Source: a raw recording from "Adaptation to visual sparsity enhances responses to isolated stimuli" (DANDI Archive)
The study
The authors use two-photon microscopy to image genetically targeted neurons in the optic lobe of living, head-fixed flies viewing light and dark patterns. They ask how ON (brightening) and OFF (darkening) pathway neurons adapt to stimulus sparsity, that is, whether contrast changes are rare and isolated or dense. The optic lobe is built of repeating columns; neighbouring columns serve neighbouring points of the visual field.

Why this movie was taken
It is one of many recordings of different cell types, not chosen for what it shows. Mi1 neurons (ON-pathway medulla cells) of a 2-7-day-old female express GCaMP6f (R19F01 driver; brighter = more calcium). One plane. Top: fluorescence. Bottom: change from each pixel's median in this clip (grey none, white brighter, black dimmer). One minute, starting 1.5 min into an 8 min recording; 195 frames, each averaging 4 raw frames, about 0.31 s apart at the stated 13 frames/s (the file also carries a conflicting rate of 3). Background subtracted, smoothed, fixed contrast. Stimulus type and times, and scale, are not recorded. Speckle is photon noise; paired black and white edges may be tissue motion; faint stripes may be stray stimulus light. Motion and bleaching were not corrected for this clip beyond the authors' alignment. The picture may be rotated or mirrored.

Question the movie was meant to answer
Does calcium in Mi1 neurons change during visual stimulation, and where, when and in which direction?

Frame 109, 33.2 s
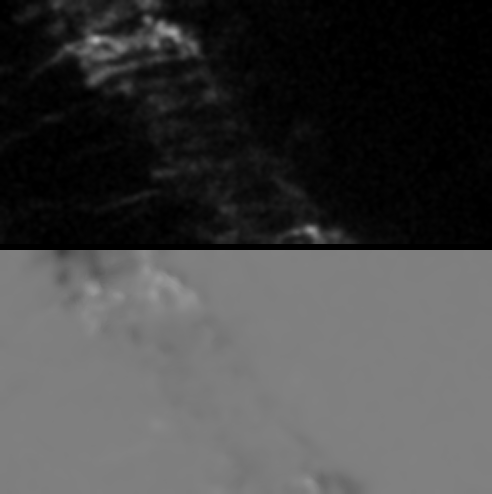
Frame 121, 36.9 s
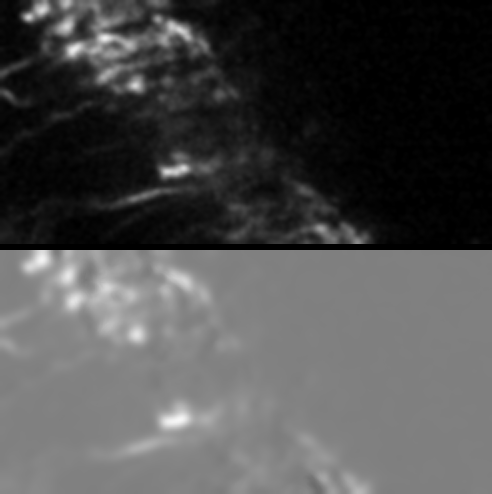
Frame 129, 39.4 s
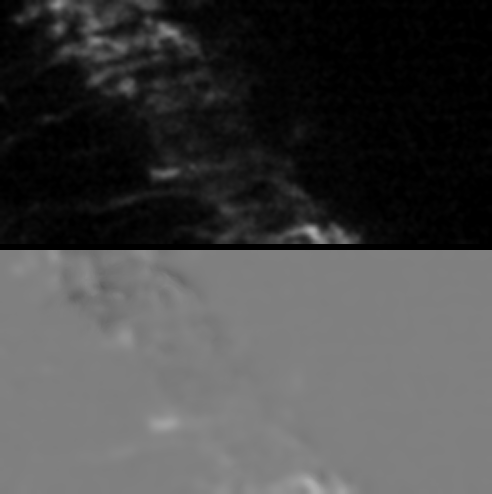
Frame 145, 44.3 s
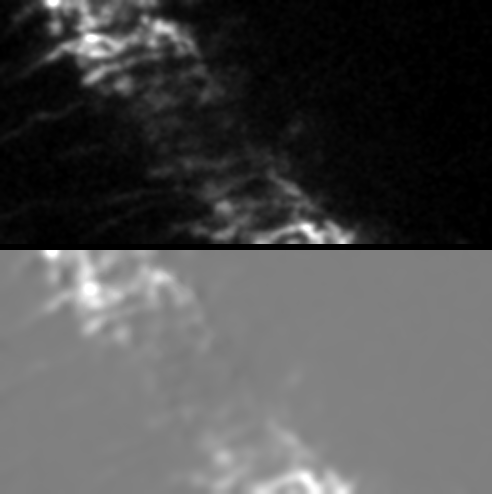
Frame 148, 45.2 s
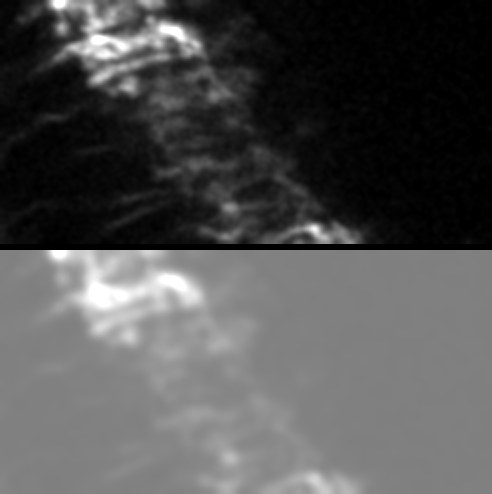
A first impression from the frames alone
Prolonged, near-solitary calcium event, probably in a single Mi1 cell. Seen: arbor and fibre jump together at about 33.5 s, while nearly all neighbouring columns are at or below median. They exceed six times their medians by 34.5-34.8 s and decay over about 8 s. That outlasts several end-group cycles, where pulses fall within 0.3-1 s. The event starts before the 35.7 s slide and is absent during the slides at 21.5 and 50 s, so focus is an unlikely cause. Known: GCaMP6f decays in a few tenths of a second, so calcium itself was probably held up. Inference: lasting light at one point in space would do this. So would cell-autonomous activity, calcium release from stores, slow extrusion, or local damage by the laser. The background predicts none of the cell-intrinsic options.

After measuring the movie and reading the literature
One fly visual column glows for eight seconds
In one fly, a single column-shaped patch of motion-vision cells brightened about seven-fold and took some eight seconds to fade while its neighbours stayed nearly quiet; lasting light at that point of view could explain it, but the cause was not tested.

No stimulus log, dark recording or calcium-independent marker is available, so what caused this event is untested. What follows is one event in one of six movies.

Mi1 neurons sit one per column in the fly medulla, each watching one point in space. The first reader saw one arbor and its fibre brighten almost alone. That is real. At 33.5 s both rise together, peaking a second later at 7.1 and 7.6 times their medians and returning near baseline by about 41-42 s. With activity common to far columns removed, the excess is over 13 standard deviations in both places. It runs along the column into the middle and, weakly, deep layers; the column above is not significant and the one below rises slightly. A single Mi1 cell is a fair inference, not a demonstration.

Two supporting arguments need correcting. The event does not precede the tissue slide: regions excluding the arbor begin to slide in the same frame. Yet that match is weak evidence of cause. Steps this large occur in 13 of 194 frame intervals, only one of three slides lit the arbor, and outside the event the arbor is dimmer when displaced. The last two points also speak against a lateral-motion artefact; depth was not measured. Second, prolonged activity is not special to this cell: one group of columns holds a 4.6 s plateau and another stays raised for over 10 s. Its strength in so small an area is unusual.

The cell looks healthy. Common pulses add on top of the event with ordinary gain, baseline is unchanged afterwards and later responses are strong. Most of its other decays fit 0.4-1.6 s, with one poorly constrained exception near 2.7 s, so calcium was probably being held up.

The likeliest cause is ordinary: sustained light at this column's point in view. Mi1 is reported to hold a plateau during lasting full-field light (PMC13211874), the nearest known result. A gaze shift is possible, since retinal movements shift receptive fields (PMC10103069), but the slide data above count against it. Against light in general, the event ignores the roughly 7 s rhythm inferred from the population. Spontaneous or movement-triggered activity is therefore not excluded.

No comparable event appears after start-up in the five other movies, where injected copies were found 12 times out of 12 in each. Averaging, smoothing and background subtraction could not create such a local rise. This is a well-measured curiosity with an ordinary explanation available; the stimulus log for these seconds would largely decide it.

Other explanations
1. Cell-intrinsic or local-network plateau (spontaneous depolarisation, store release, lost inhibition): ~0.22. For: strongest sustained event, nearly one column, off the inferred rhythm. Against: similar-length plateaus in other columns. Permanently slow extrusion or buffering is disfavoured because most other responses of this cell fall in 0.4-1.6 s. Untested: darkness.
2. Movement-triggered calcium entry (stretch): ~0.06. For: same-frame onset. Against: 1 of 3 slides; ~7% chance match.
3. Axial focus shift: ~0.08. For: simultaneous onset. Against: 9-10 fold rise of structures already visible, while neighbours are unchanged; 18 displaced frames are dark; decay ignores position. Depth was never measured.
4. Laser damage: ~0.03. Normal baseline and responses afterwards. Laser power untested.
5. Display, averaging, splice or decoder artefact: ~0.01. Unassigned or unknown: ~0.05.

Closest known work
Nearest: PMC13211874 (opened passages): GCaMP6f in Mi1; full-field light evokes a transient then a sustained plateau until light-off; silencing C2 enhances the peak, which then slowly decreases. Same: cell, indicator, plateau. Different: full-field light, averaged cells. Left as new: one unexplained event in one column, with no known stimulus.
PMC10103069 (opened passages): retinal movements, including spontaneous ones, shift receptive fields and activate visual neurons (LC14, HS, VS). Not Mi1.
PMC8967382 (opened passages): L1 and L3 carry sustained luminance signals and L3 contacts Mi1; L1 calcium rises with darkness.
PMC11452489 (opened passages): spontaneous plateaus in cultured mammalian neurons, ~0.2-0.5 s; far shorter.
PMC10168698 (abstract only, not opened): walk-correlated brain activity.

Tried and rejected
Saturation: one frame only. Motion-corrected and local-maximum traces keep the time course. Lateral displacement does not reproduce it. Global pulse as cause: far columns show no matching rise. Tm3 flash near frame 90: only ~2.5 s. Detector: a check crashed at the Tm2 movie; rerun edge-excluded and calibrated by injection. Same-frame movement as proof of cause: weakened by the 13/194 base rate and 1 of 3 slides. Raw-data processing: 4-frame averaging blurs onset order within ~0.3 s; 1 px smoothing spreads edges; whole-frame background subtraction and fixed contrast cannot create a local rise; the bottom panel's median affects only that panel and the event is in the top one. One plane cannot exclude an axial shift, and one minute of eight cannot give a rate. The 13 frames/s rate conflicts with a stated 3; if wrong, all durations stretch together. Literature on GCaMP6f decay not searched (limit).

